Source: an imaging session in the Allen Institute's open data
# A motor cortex neuron that burst more during trials and earned less

For half an hour, one neuron in the motor cortex of a mouse controlled the animal's water supply. It won ten of the first fifteen trials and none of the last sixty-four. At first it burst almost only after the water had been won. Ten minutes later it was bursting several times a minute during the trials themselves, and it kept doing so to the end. Meanwhile its resting fluorescence sank by a fifth, away from the fixed level it had to reach, so that each burst bought less.

The neuron also had a role of its own. Its largest bursts came about three seconds after a reward, as drinking wound down, and three other cells were active with it. When the mouse kept licking the burst tended to come later, sometimes late enough to fall into the next trial and help win it. The session shows how a cell's existing place in behaviour, and a slow fading of its signal, can shape what an animal is rewarded for.

## The circuit and the task

The 19 cells lay 125 micrometres deep in primary motor cortex, in upper layer 2/3, of a five-month-old female mouse. She carried the red calcium indicator jRGECO1a under the Thy1 promoter, which labels cortical pyramidal neurons (Dana and colleagues, 2018, PLoS One). The cells are therefore presumably excitatory neurons, which brighten when they fire. The mouse was apparently also prepared for labelling noradrenaline neurons in the brainstem, but no signal here can be assigned to that system.

Each of 152 trials began with a tone and a water spout out of reach. Whenever one chosen cell, the conditioned neuron, was brighter than a threshold, the spout moved towards the mouth. Nine steps within ten seconds, followed by a lick, earned water. The loop worked as designed: 99% of steps followed a threshold crossing by this cell, typically by less than a third of a second.

In published work with this task and a different indicator, mice raise the conditioned neuron's activity within tens of trials, more than that of surrounding cells, and their success rate climbs (Daie and colleagues, 2026, bioRxiv preprint). This mouse's training history is not available.

Below, responses are given as percentages of a cell's resting brightness. A burst is a brief rise of at least 30%, presumably several spikes. Bursts "during trials" exclude the six seconds after each reward.

## The neuron sank away from its threshold

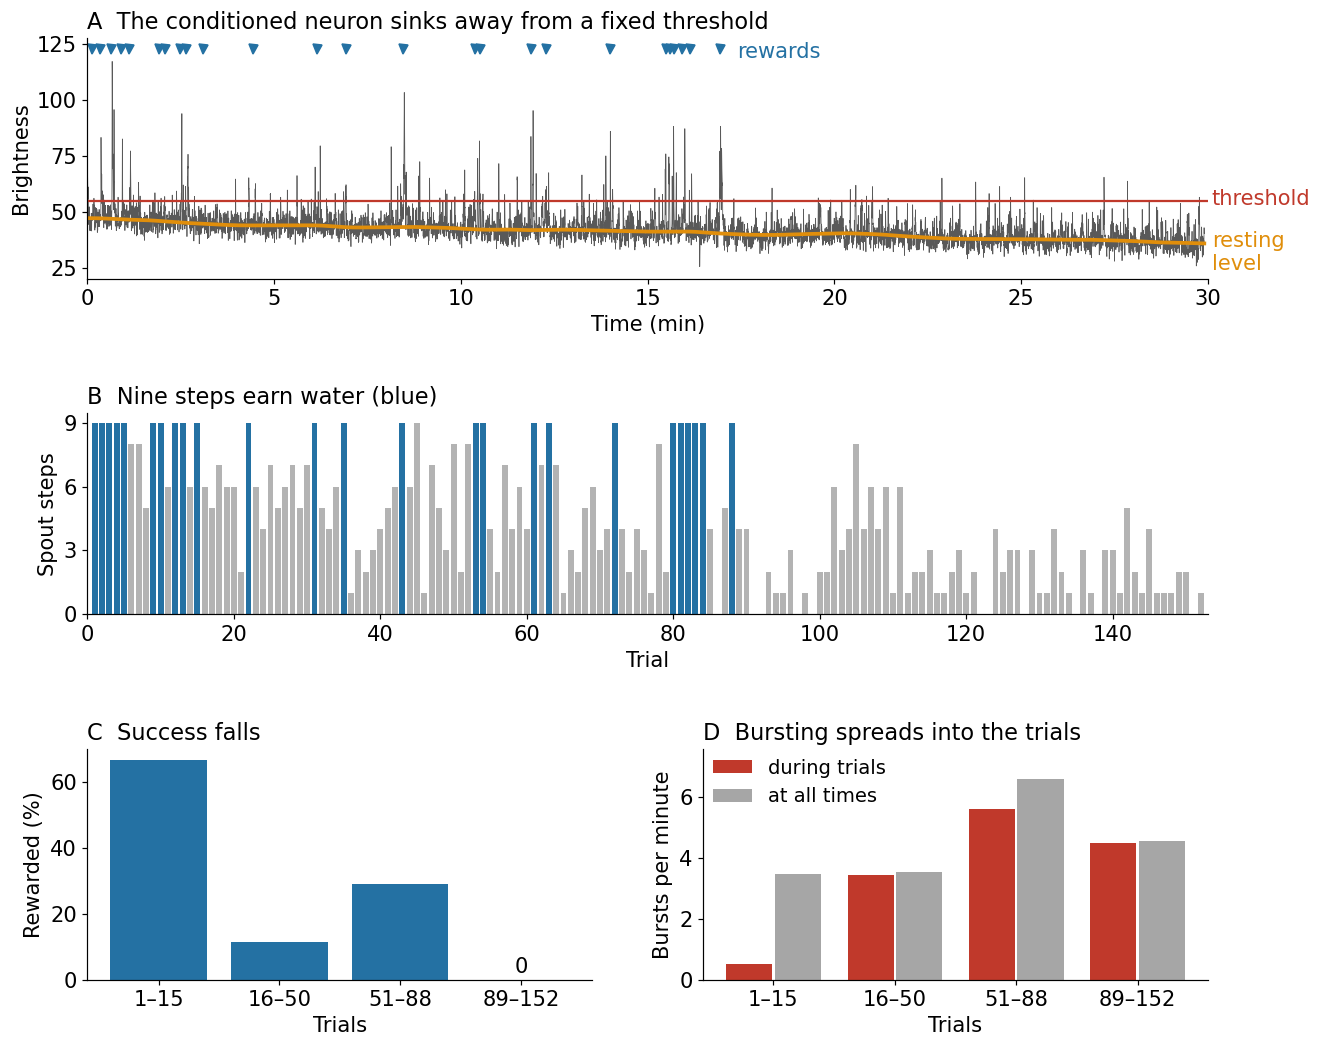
The mouse earned 25 rewards in all. Success was 67% over trials 1 to 15, 11% over trials 16 to 50 and 29% over trials 51 to 88. The last reward came at 17 minutes, and more than twelve minutes of failure followed.

Between the first and last few minutes the conditioned neuron dimmed by 19%, and the threshold was not lowered to follow it. At first the cell had to brighten by 19% to move the spout. By the end it had to brighten by 47%. A moderate burst, of about 40%, bought 3.6 steps in the first nine minutes and 1.1 steps in the last six.

The dimming explains much of the collapse. If the cell's recorded activity in the last 64 trials is lifted back to its original resting level, it would have won an estimated 33 of them. The same estimate without that lift gives one win, close to the real result of none. Scaling the whole signal up instead gives 57 wins, while undoing only the milder dimming common to the other cells gives five. These estimates assume that the mouse would have behaved the same way, and many of the recovered wins would have owed something to noise.

The neuron also lost most of its strongest bursts. During trials, those above 60% fell from 1.7 per minute in trials 51 to 88 to 0.5 afterwards. Even at the resting level of that middle period, the last 64 trials would have yielded only two to nine wins, well short of its 29% success.

Loss of thirst is a poorer explanation. The mouse collected every reward within 0.2 seconds of the spout's arrival. After the last reward the spout came at least six steps closer on only five trials, and she licked it on four. In the final 41 trials it never came that close, so her motivation at the very end is unknown.

## The first rewards needed no bursts, and the later ones did

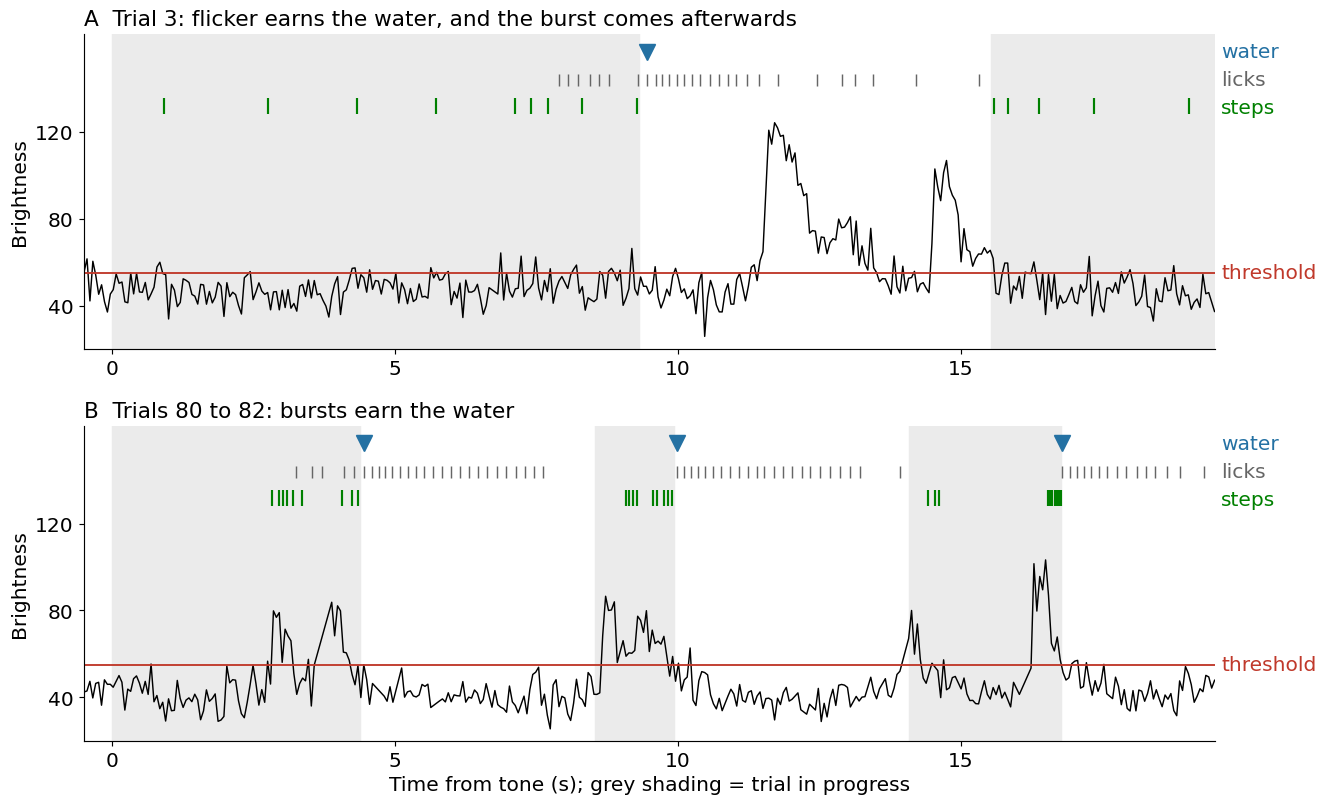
The early success was largely unearned. The threshold started only about one and a half times the frame-to-frame noise above the cell's resting level. In the first fifteen trials the signal was above threshold 11% of the time, and measurement noise alone would have put it there about 7% of the time. Only 9 of the 123 spout steps in those trials accompanied a burst. The spout crept forward on flicker, possibly helped by single spikes too small to resolve.

By trials 51 to 88, bursts accompanied 128 of 209 steps. The cell's highest point in a winning trial was typically about 20% above rest for the first ten rewards and about 90% for the last ten. Some of that contrast is forced, since a more distant threshold lets only large bursts win.

But the neuron itself changed too. Its rate of bursting during trials rose from 0.5 per minute in the first fifteen trials, a single burst in two minutes, to 3.4 and then 5.6 per minute (first against third period, p = 0.001). It was 4.6 per minute after the rewards stopped. The rise was also present in failed trials alone. Dimming did not create it: with bursts defined by absolute size, the rate still went from 0.5 to 4.5 per minute, before falling back to 2.8. Counting smaller events as well gives a more modest change, from 2.0 to 7.7 per minute.

Total bursting changed much less, because the cell already burst freely after its early rewards. Counted at all times, the four periods held 3.5, 3.6, 6.6 and 4.6 bursts per minute.

The rise during trials could be operant learning, in which reward strengthens the inputs that preceded it. Several things argue for caution. The conditioned neuron's gain in event rate, 5.6 per minute, was far above the median of less than one in the other cells, but it was not the largest. Three cells with no control over the spout gained 3.4 to 6.7 events per minute. The new bursts were spread evenly across the ten-second trial, and they persisted without reward. A mouse that fidgeted more as water became scarce might produce the same pattern, and there are no traces from before the task to show the cell's usual rate.

## Four cells become active late in drinking

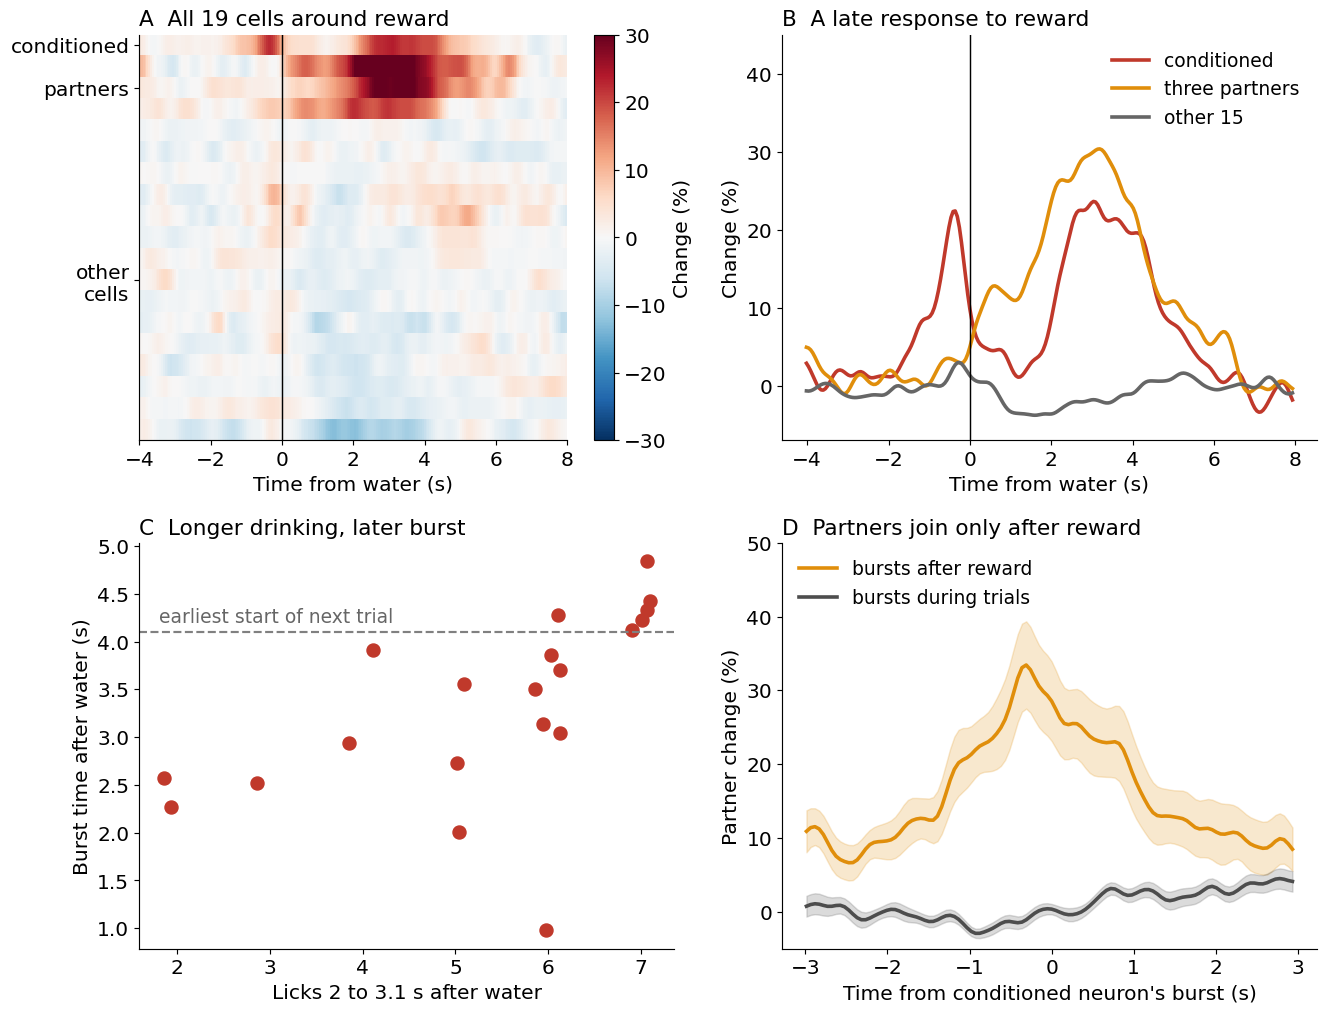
Reward divided the population sharply. Between 1 and 3.5 seconds after water, four of the 19 cells were brighter than at matching moments of nearby failed trials. The conditioned neuron was up by 16%, and three others, called its partners here, by 20%, 25% and 36%. Each was raised after 19 to 22 of the 25 rewards, and none declined reliably over the session.

These responses were slow. Two partners began to rise in the first second, but the four cells peaked 2.0 to 3.5 seconds after the water. Licking was fastest in the first second, at seven licks per second, and had slowed to five by the third. The conditioned neuron was nearly quiet during the fastest licking. It then burst after 20 of the 25 rewards, whereas comparable stretches away from reward held a burst about a quarter of the time. These bursts were its largest, with a median size of 67% against 39% during trials.

Eight other cells dimmed during drinking. Seven fell by only 2 to 5%, which could reflect a quieting of the surrounding mesh of axons and dendrites. The eighth, the most frequently active cell in the sample, fell by 12% and was below its usual level after 23 of 25 rewards. Drinking thus appears to favour a small group while much of the nearby activity subsides. Local inhibition recruited by that group is one possible mechanism, and the mouse holding still to drink is another.

Brain movement is an unlikely source of the late response. The largest displacement came around the delivery of water, two to three seconds before most of the peaks, and movement, measured once a second, explained no more than about 3% of the variation in any of the four cells. Brief licking at a dry spout did not reproduce the response either. Over 25 such bouts the partners rose by only 2 to 5%, and the conditioned neuron did not rise. Dry bouts were short, typically five licks, so water and prolonged licking cannot be told apart. In rat prefrontal cortex, much apparently reward-related firing is tied to the act of consumption (Horst and Laubach, 2013, Frontiers in Neuroscience), and the same may hold here.

## The largest burst comes as licking slackens and can spill into the next trial

The conditioned neuron's largest burst after a reward did not keep a fixed delay. When licking had already slackened in the third second, it came at a median of 2.7 seconds. When the mouse was still licking steadily, it came at 4.0 seconds. Across the 20 bursts, the rank correlation between continued licking and burst time was 0.73 (p < 0.001), or 0.68 after allowing for time in the session.

The link is loose, however. Eight of these bursts peaked as the spout was withdrawn or just after, so withdrawal itself may have set them off. Without them the correlation was 0.43 (p = 0.16). The cell also sometimes burst in the midst of fast licking, and the time of its first burst showed no reliable link to licking. The simplest reading is that it fires most as a drink winds down, perhaps with swallowing or a shift of posture. Merely stopping the tongue seems not to be enough, since the cell did not brighten at the end of dry bouts.

The timing had consequences. The task postponed the next trial if the cell was above threshold about two and a half seconds after a reward. This happened eight times, by up to four seconds, and six of those were among the first nine rewards. As the session went on the mouse kept up fast licking for longer, and a late burst could slip past this check and coincide with the next tone, 4.1 seconds after the water.

In trials 51 to 89, the spout advanced 3.7 steps in the first second and a half of trials that followed a reward, against 0.6 steps after a failure (11 and 28 trials, p < 0.001). Earlier the advantage was slight, 1.6 steps against 1.0. Trials 80 to 84 were five consecutive wins. In the last four of them, 25 of the 38 steps came in that opening second and a half, and one trial was won in 1.4 seconds. What looks like a minute of mastery was probably, in good part, one reward setting off the burst that helped earn the next. Nothing shows that the mouse did this on purpose.

## The partners do not join bursts made during trials

One way to control a neuron would be to recruit the group it already belongs to. That did not happen here. Around the conditioned neuron's 26 bursts after rewards, its partners were on average 29% above their usual level. Around its 99 bursts during trials they did not move, with a change of −0.4%.

The correlations agree. Over the whole session the conditioned neuron's correlation with each partner was 0.17 to 0.27. Away from rewards it was between about zero and 0.08, no more than is typical among the other cells. Their frame-to-frame noise was independent, so these were not repeated measurements of one cell.

The four cells therefore look like recipients of a common drive during drinking, with little sign that the conditioned neuron excites the other three. Its bursts during trials probably come from a different input. Those bursts were accompanied by only small rises elsewhere, of 6% or less in any sampled cell, so they were not part of a surge across the whole field.

## The reward cells dimmed most

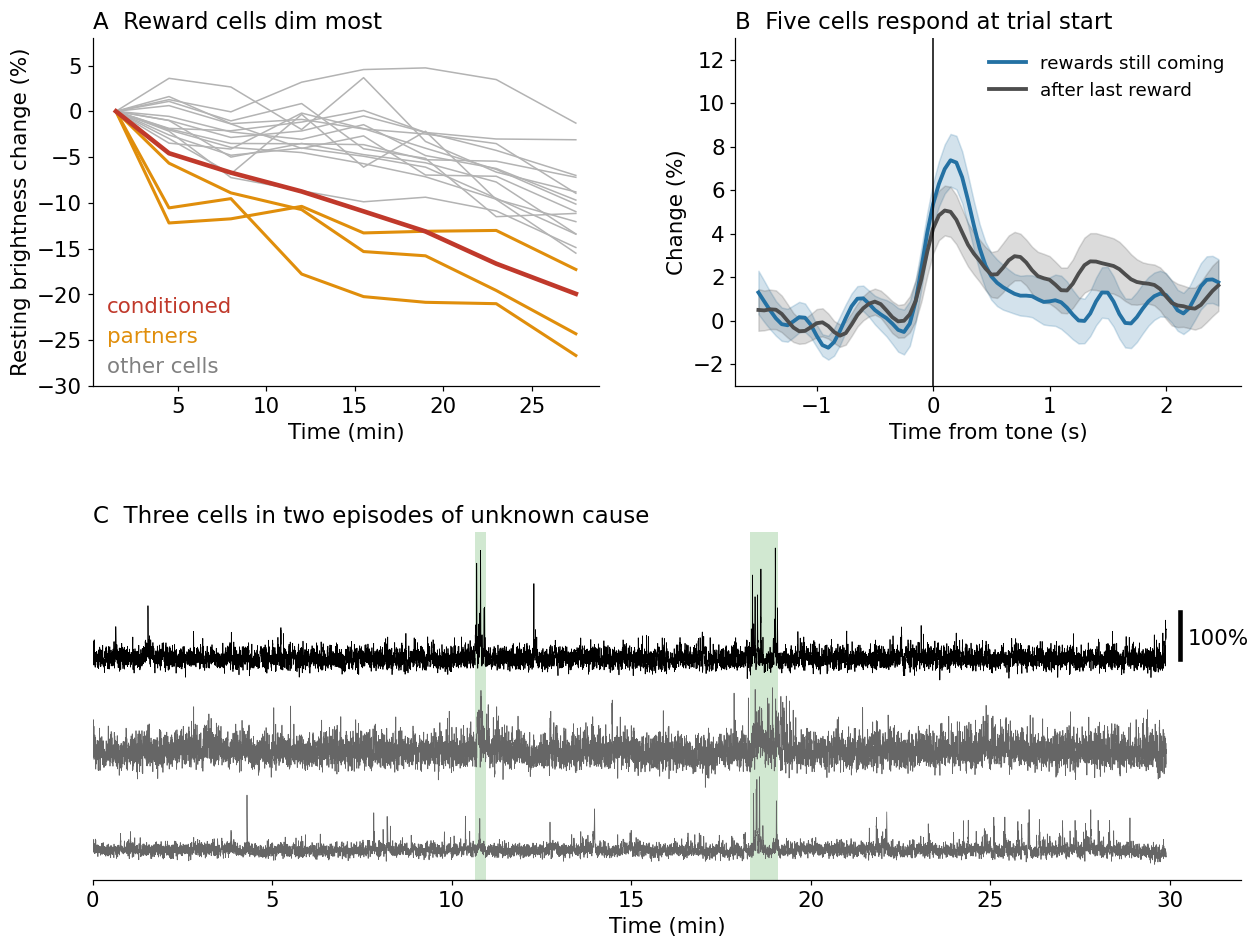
Every cell was dimmer at the end than at the start, but not equally so. The 15 cells outside the reward group lost a median of 10.5% of their resting brightness, measured away from rewards. The conditioned neuron lost 19%, and its partners 17%, 24% and 27% (p < 0.01 for the group against the rest, a comparison made after seeing the data). Much of the gap opened early, as the first run of rewards ended, and without the first three minutes it is no longer reliable (p = 0.08). After the last reward the two groups faded at similar rates.

The shared loss is plausibly bleaching or a slow optical change. The estimated focal plane shifted little, and the dimming continued through an abrupt correction of the image position. The extra loss has at least two possible explanations. These cells may fire steadily at a low rate when a thirsty mouse is being rewarded often, and lose that firing as rewards thin out. In that case, part of the apparent baseline was neural activity, and failure could feed on itself: fewer rewards would lower the resting signal, which would yield fewer rewards.

Alternatively, activity may speed bleaching. Purified jRGECO1a bleaches much faster with calcium bound than without, at least under one-photon illumination (Dana and colleagues, 2016, eLife). Against that, the most frequently active cell here dimmed about as much as the rest. Both explanations are guesses, and the four cells could also share a patch of tissue that dimmed for unrelated reasons.

## Other cells follow the trial start, or something outside the task

A separate set of five cells responded briefly when a trial began, on average by about 5% and in the strongest case by 11%. The response was already rising at the tone and peaked within about a quarter of a second. The spout was sent back to its starting position just before the tone, so sound, vibration or a small startle could each be the trigger.

This response outlasted the rewards. It averaged 5.9% while water was still being earned and 4.4% afterwards, a difference within chance. It therefore does not need recent success, as expected of a sensory or orienting signal. The conditioned neuron gained a response of about 6% after rewards had ceased (p = 0.02), but five other cells changed as reliably, up or down, so this is weak evidence of new coupling to the cue.

The most unusual cell was one of the five that responded at trial start. It produced 11 of its 13 largest transients, reaching 240%, in two episodes near 11 and 18 minutes that together lasted just over a minute. Two other cells were raised across these episodes, by 21% and 9% on average, the second mainly in the later one. The conditioned neuron was unaffected. The spout stayed out of reach, and sideways brain movement was no greater than usual. An occasional behaviour such as grooming would fit, but the videos of the mouse's face were not available to check. A cell that looks nearly silent in this task can evidently be driven hard by something else.

## What this session adds

This is one mouse and 19 hand-picked cells, so the fractions are not a census of motor cortex. Within that sample, neurons in the same small field followed different events: the start of a trial, the later part of a drink, and rare episodes of unknown cause. The cell given control of the spout belonged to the drinking group, yet it could also burst independently of that group, and did so more after the first few minutes. Its record of wins was a poor guide to any of this. The early wins came largely from noise, the later winning streak drew on the aftermath of reward, and the long final failure came while the neuron was still bursting, though seldom strongly.

